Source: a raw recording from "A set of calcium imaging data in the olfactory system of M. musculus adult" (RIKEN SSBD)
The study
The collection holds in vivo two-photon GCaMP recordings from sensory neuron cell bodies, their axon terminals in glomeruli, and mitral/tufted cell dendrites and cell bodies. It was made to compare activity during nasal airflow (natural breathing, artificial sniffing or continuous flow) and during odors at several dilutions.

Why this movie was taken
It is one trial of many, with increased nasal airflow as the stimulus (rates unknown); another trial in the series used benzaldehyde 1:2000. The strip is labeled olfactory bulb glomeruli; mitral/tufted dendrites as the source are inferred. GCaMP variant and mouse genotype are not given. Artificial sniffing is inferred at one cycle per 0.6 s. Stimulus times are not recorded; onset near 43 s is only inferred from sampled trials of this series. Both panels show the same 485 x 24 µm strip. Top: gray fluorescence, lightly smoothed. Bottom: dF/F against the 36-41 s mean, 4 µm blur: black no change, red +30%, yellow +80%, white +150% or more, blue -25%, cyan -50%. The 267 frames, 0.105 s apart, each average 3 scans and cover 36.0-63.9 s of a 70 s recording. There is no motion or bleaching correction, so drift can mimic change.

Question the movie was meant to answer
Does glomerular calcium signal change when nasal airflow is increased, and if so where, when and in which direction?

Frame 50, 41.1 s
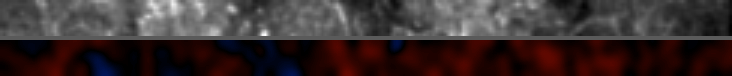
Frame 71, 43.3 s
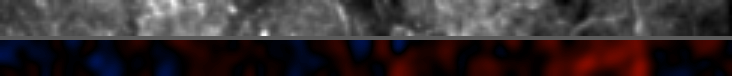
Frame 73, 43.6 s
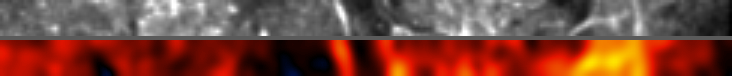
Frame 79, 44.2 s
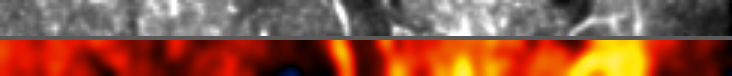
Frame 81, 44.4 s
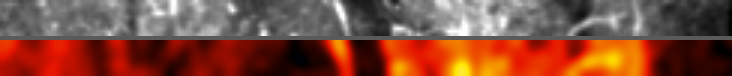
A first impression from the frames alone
A shared calcium dip just before onset resembles the later undershoot. Seen: from about 42.6 to 43.2 s the strongest neuropil sits 5-8% below baseline with only a weak sniff crest. At 43.1 s the outermost territory and the neuropil before the gap are also low, while the central glomerulus is near baseline. The signal then jumps. After 55.7 s the same neuropil and upright process are again lowest, again with a reduced sniff swing. Inference: resting airflow may supply a tonic drive that lapses briefly as the flow is switched, and lapses longer when the stimulus ends. On this reading the late deficit would be loss of baseline drive, with no need for adaptation or inhibition. The earlier notes describe the dip but do not link it to the undershoot. Similar troughs occur at rest (36.7 s, 41.6 s), so one trial may show chance alignment.

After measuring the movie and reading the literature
Dip before airflow differs from later dimming
In one recording, parts of the mouse smell centre dimmed by 3-5% just before airflow rose, but the pattern of that dip does not match the longer dimming afterwards, and its cause (chance, slight tissue movement or a change in flow) cannot be told.

The claim needs three tests: a record of nasal flow, an average over airflow trials, and a match between dip and late maps. The first two cannot be run. The third came out against the claim.

Seen: in one airflow trial (the only one available), the most airflow-sensitive neuropil averages -5.2% over 42.5-43.25 s and the outermost territory -3.5%, while the central glomerulus stays at +0.3%. A high bout within the baseline exaggerates the neuropil figure, which is -3.2 to -4.7% against other baselines. The sniff crest is weak but on time, and its size is what its low level predicts from the 11 earlier cycles. The odor trial of the same strip is flat in the same window (0 of 1), but it did not test a flow switch.

Is the dip beyond chance? In the neuropil alone, no: about one surrogate in five contains one as deep. Neuropil and outer territory falling together is rarer, none of 5000 surrogates in one model and p=0.002-0.009 in two others. These regions were chosen after the fact. A quarter-pixel sideways shift appears in 6 of 8 dip frames against 4 of 62 earlier ones, but predicts under 1% change; a focus change cannot be measured. So chance, slight movement and a state or flow change all remain.

The resemblance to the late deficit fails. The maps correlate at 0.28; a quarter of resting windows do as well or better, and none of 2349 surrogate neuropil dips matched as poorly. The late map mirrors the evoked response (r=-0.80) and includes the central glomerulus; the dip does not (r=-0.24). What they share is that the same neuropil is lowest, which also dominates resting fluctuations.

The late deficit is real: down to about -13% near 61 s, sparing the first glomerulus, with a 1.66 Hz rhythm at the resting phase and about a third of the resting amplitude. Stopping airflow abolished the slow rhythm in anesthetized rats (PMC3027679), so a full stop is unlikely. Lower flow, adaptation, inhibition and slow focus change are not separated.

That resting airflow supports bulbar baseline activity is already known. Averaging and blurring could not create the dip; baseline choice enlarged it. The likely source paper could not be read. What remains is a single unexplained dip. The proposed link to the undershoot is not supported.

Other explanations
1. Small tissue movement or focus change (about 30% as main or contributing cause of the dip). For: 6 of 8 dip frames register +0.25 pixel sideways against 4 of 62 earlier frames; the gap process and a spot at columns 175-182 brighten. Against: that shift predicts only -0.8% in the neuropil and -0.2% in the outer territory. Depth shifts cannot be measured. The registration recovered 12 of 12 injected shifts to within 0.25 pixel, so a quarter pixel is at its limit.
2. Neural state change or local inhibition before onset (about 15%). For: bright structures beside dim neuropil, unusual joint fall. Against: single event, no independent test.
3. Brief partial lapse of resting flow (about 10%). For: timing, several regions low, weak crest. Against: crest on time; central glomerulus, clearly sniff-modulated at rest, stays at +0.3%; map mismatch. A full stop lasting the whole window is disfavoured.
4. Bleaching or display scaling: unlikely (other regions near zero, immediate rebound). Baseline choice does enlarge the neuropil dip by up to 2 points.
Late deficit: full flow stop disfavoured by the persisting 1.66 Hz rhythm; lower flow, adaptation, inhibition and slow focus change remain.

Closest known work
PMC3027679 (Courtiol 2011; passages opened), nearest: artificial airflow in anesthetized rats. With deodorized flow OFF the slow rhythm was never seen and 75% of cells in the pattern analysis had null activity; low flow lowered mitral firing (41 to 24 Hz). Same: resting flow gives baseline drive and rhythm. Differs: rat, electrodes, steady conditions; no pre-onset dip or undershoot in the passages read.
PMC13116878 (passages opened): nostril plugging in awake mice lowered basal glomerular calcium to 0.78 of control, reversibly. Same: airflow sets baseline calcium. Differs: tens of minutes, other sensor, mixed cell types.
PMC7378796 (passages opened): baseline sniff-locking of calcium in 67.5% of tufted and 17.8% of mitral cells in anesthetized mice. Same: resting sniff rhythm. Differs: cell bodies, no flow step.
PMC8007577 (not opened) and PMC6397952 (not opened): background only.
Left as new: at most one unexplained pre-onset dip in one trial.

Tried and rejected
A first reading that the dip was simply chance (about 75%) was lowered after joint surrogates of two regions (0 of 5000; p=0.002 and 0.009) went against it. A first statement of no lateral shift was corrected: a finer search found 0.25 pixel in 6 of 8 dip frames, too small to explain the fall. Removing the evoked and sniff maps left dip-late r=-0.16. The late rhythm is strongest in the neuropil but exceeds noise to some degree in all six regions measured, so a common component, such as sniff-linked movement, is not excluded. Scans averaged in threes (0.105 s) are short against the 0.6 s sniff and cannot create a 0.8 s dip. The 4 µm blur can spread bright structures but not a fall across the 46 µm neuropil. Only 36-63.9 s of 70 s was available, which limits the resting sample. 'Not real' refers to the claimed resemblance, not to the dip itself.

